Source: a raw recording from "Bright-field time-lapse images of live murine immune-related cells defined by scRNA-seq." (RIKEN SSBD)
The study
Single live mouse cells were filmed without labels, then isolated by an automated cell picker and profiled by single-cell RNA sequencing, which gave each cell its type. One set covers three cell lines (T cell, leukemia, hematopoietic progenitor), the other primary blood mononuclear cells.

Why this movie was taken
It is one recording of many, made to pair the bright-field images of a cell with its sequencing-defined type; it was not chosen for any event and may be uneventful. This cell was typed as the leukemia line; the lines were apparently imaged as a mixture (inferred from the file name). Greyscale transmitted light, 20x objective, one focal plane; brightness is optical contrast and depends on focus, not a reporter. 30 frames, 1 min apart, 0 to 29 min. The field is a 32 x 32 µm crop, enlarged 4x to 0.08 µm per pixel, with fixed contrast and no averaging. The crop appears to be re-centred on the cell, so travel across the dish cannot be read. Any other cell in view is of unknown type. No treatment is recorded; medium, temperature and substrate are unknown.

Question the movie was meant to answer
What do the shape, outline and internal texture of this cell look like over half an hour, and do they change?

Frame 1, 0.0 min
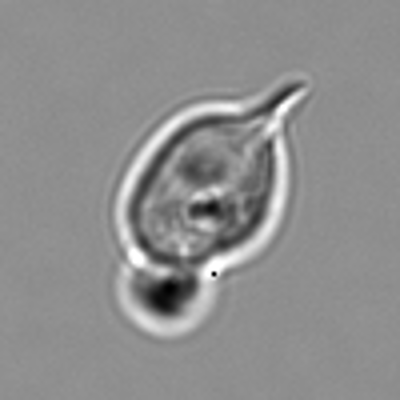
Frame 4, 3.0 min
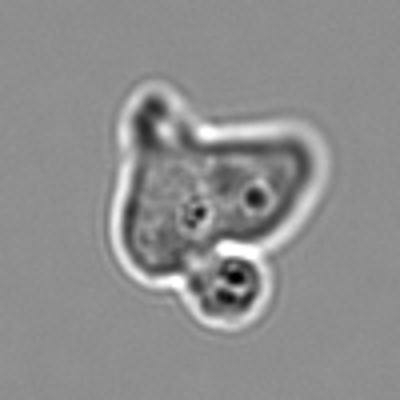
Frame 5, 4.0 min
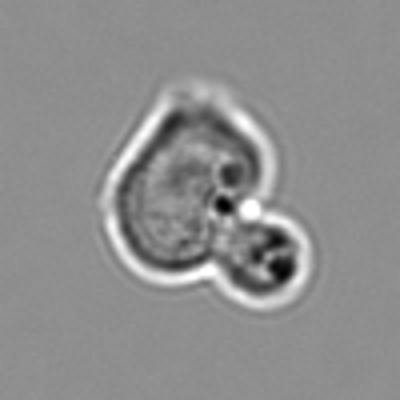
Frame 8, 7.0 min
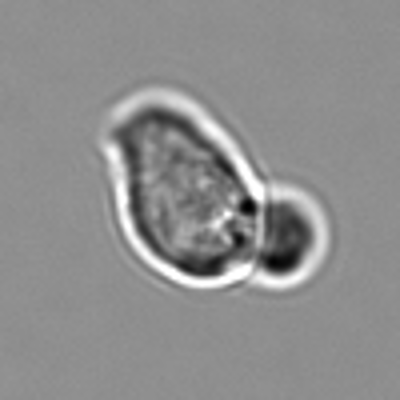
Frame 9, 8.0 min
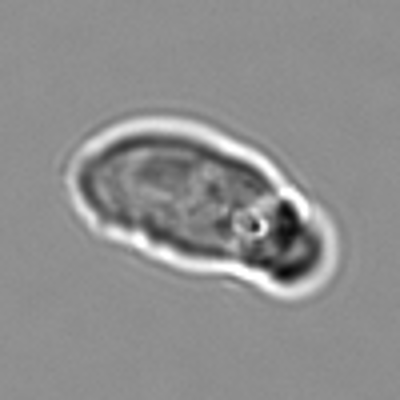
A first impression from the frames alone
A 5-6 µm rounded body stays attached for the whole recording while the main body deforms strongly. Seen: the body is present in all 30 frames at near-constant width. In some frames it joins through a mottled, unwalled neck (4, 9-11, 13, 24-26 and 29 min). In others it looks sealed off (7, 14, 18, 21, 28 min). Known: ordinary blebs retract within a few minutes, so a plain bleb is unlikely. Inference: it may be a stable uropod-like knob with a constricted neck, a cytoplasmic fragment nearly pinched off, or a small or dying cell held by adhesion. The distinction matters because an attached cell could add its RNA to the transcriptome used to type this cell.

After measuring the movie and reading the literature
Leukemia cell keeps a rounded rear knob
One mouse leukemia cell keeps a dark round knob about 5 µm wide in all 30 frames over half an hour while the rest of it changes shape; it is most likely the cell's ordinary tail (uropod), but no test available here can exclude a small attached body.

What cannot be settled comes first. Whether the knob belongs to the cell needs a DNA and membrane stain with a z-stack, dye exchange across the neck, or the RNA profile. None is available, and I had no movie of two cells known to be only touching.

What is seen, in one cell: a round, dark knob stays attached in 30 of 30 frames at 5.31 ± 0.32 µm with no net trend, while the body goes from nearly round to almost twice as long as wide. An ordinary bleb would grow and retract within minutes (established knowledge), so that reading is poor.

The likeliest answer, about 65%, is a uropod, the contracted tail of a crawling white blood cell. The best evidence comes from siblings: 2 of 5 make such knobs themselves. A progenitor goes from no knob to a cap, a tapered tail and a necked knob within about three minutes, keeps it about ten, and merges it into a broad tail. Another leukemia cell starts with a knob, absorbs it by frame 10 and later forms a similar pole. These self-made knobs also show lines across the junction, so the 'sealed' frames at 7, 18 and 21 min do not mean a separate body. In the main cell all 11 protrusions detected, in 8 frames, lie on the far side, though excluding the zone beside the knob favours that. The long axis lies within 30° of the knob in 17 of 30 frames, about 10 expected.

Several results count against it. Constant size for the whole recording occurs in 0 of 5 siblings. The knob is darker relative to its body than in all but one sibling fit. Dark granules are barely concentrated near it (26% against 22%). Granular cytoplasm seems to run through the neck at several times, but touching cells can lose the halo between them. An attached small body therefore keeps about one in four. Re-centring hides travel, so 'rear' is inferred, and the concern about foreign RNA stays untested.

Could processing have made it? Fourfold enlargement from 0.32 µm pixels smooths edges and limits what the neck can show, and one focal plane projects overlapping parts together, so the lines and open necks could be optical. The knob spans about 17 original pixels, frames were neither averaged nor repeated, so its presence and size are not products of processing. The crop does not cut it.

The record does not mention it and no paper was found. The nearest opened paper describes stable uropods on human leukemic T cells (PMC2808253). What is left as new is one unusually constant example.

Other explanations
(1) Separate small body held by adhesion (apoptotic body, fragment, small cell), about 25%. For: constant size and roundness in 30 of 30 frames, no such constancy in 0 of 5 siblings, darker than nearly all sibling knobs. Against: apparent continuity at several times and self-made knobs in 2 of 5 siblings. Not excluded, because touching cells can lose the halo between them. (2) The cell's own fragment almost or fully pinched off, about 7%: no detachment or progressive narrowing seen in 30 frames. (3) Ordinary bleb, about 2%: no growth or retraction in 29 min. (4) Imaging artefact, about 1%: it moves with the cell in 30 distinct frames.

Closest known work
Nearest, PMC2808253 (opened, passages): CCRF-CEM leukemic T cells form a stable uropod that sets the migration axis; without microtubules, uropod-like protrusions are transient and retract. Same: lasting rear structure on a leukemic cell. Differs: human cells, chemokine on ICAM-1, markers used; no constant-diameter knob in the passages read. PMC9763939 (opened, passages): B-leukemia lines under confinement have pronounced uropods with endocytic vesicles; differs in species, confinement, labels. PMC7010256 (opened, passages): CLL cells polarise with leading edge and uropod like blood progenitors; coarse shape scoring. PMC3619129 (opened, passages): T-cell contracted tail, enlarged in some cells with active ezrin. PMC10516525 (abstract only): doublets in scRNA-seq. Left as new: only one cell whose knob kept its size and narrow neck for half an hour, measured without labels.

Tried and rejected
Neck width from halo gaps: erratic (0.9-9.1 µm), dropped. 'Farthest point from knob' angle: biased by its search sector, dropped. Granule clustering near the knob: 26% of dark area within 3 µm against 22% of interior, above expectation in 19 of 30 frames, too weak; does not support the uropod reading. Open-path junction score: below half the free edge in 30 of 30 main frames and 14 of 14 sibling fits, but it takes the most open of 21 rays and has no negative control, so not used as evidence of continuity. Protrusion detector at frame 18 took the cell body as a protrusion, so its three residues, one of them at 10° from the knob, are left out. Sibling fits: frame 18 of the progenitor failed and frame 1 drifted from its starting point and is not used as a knob. A script with a syntax error gave nothing; one search was refused because none were left.

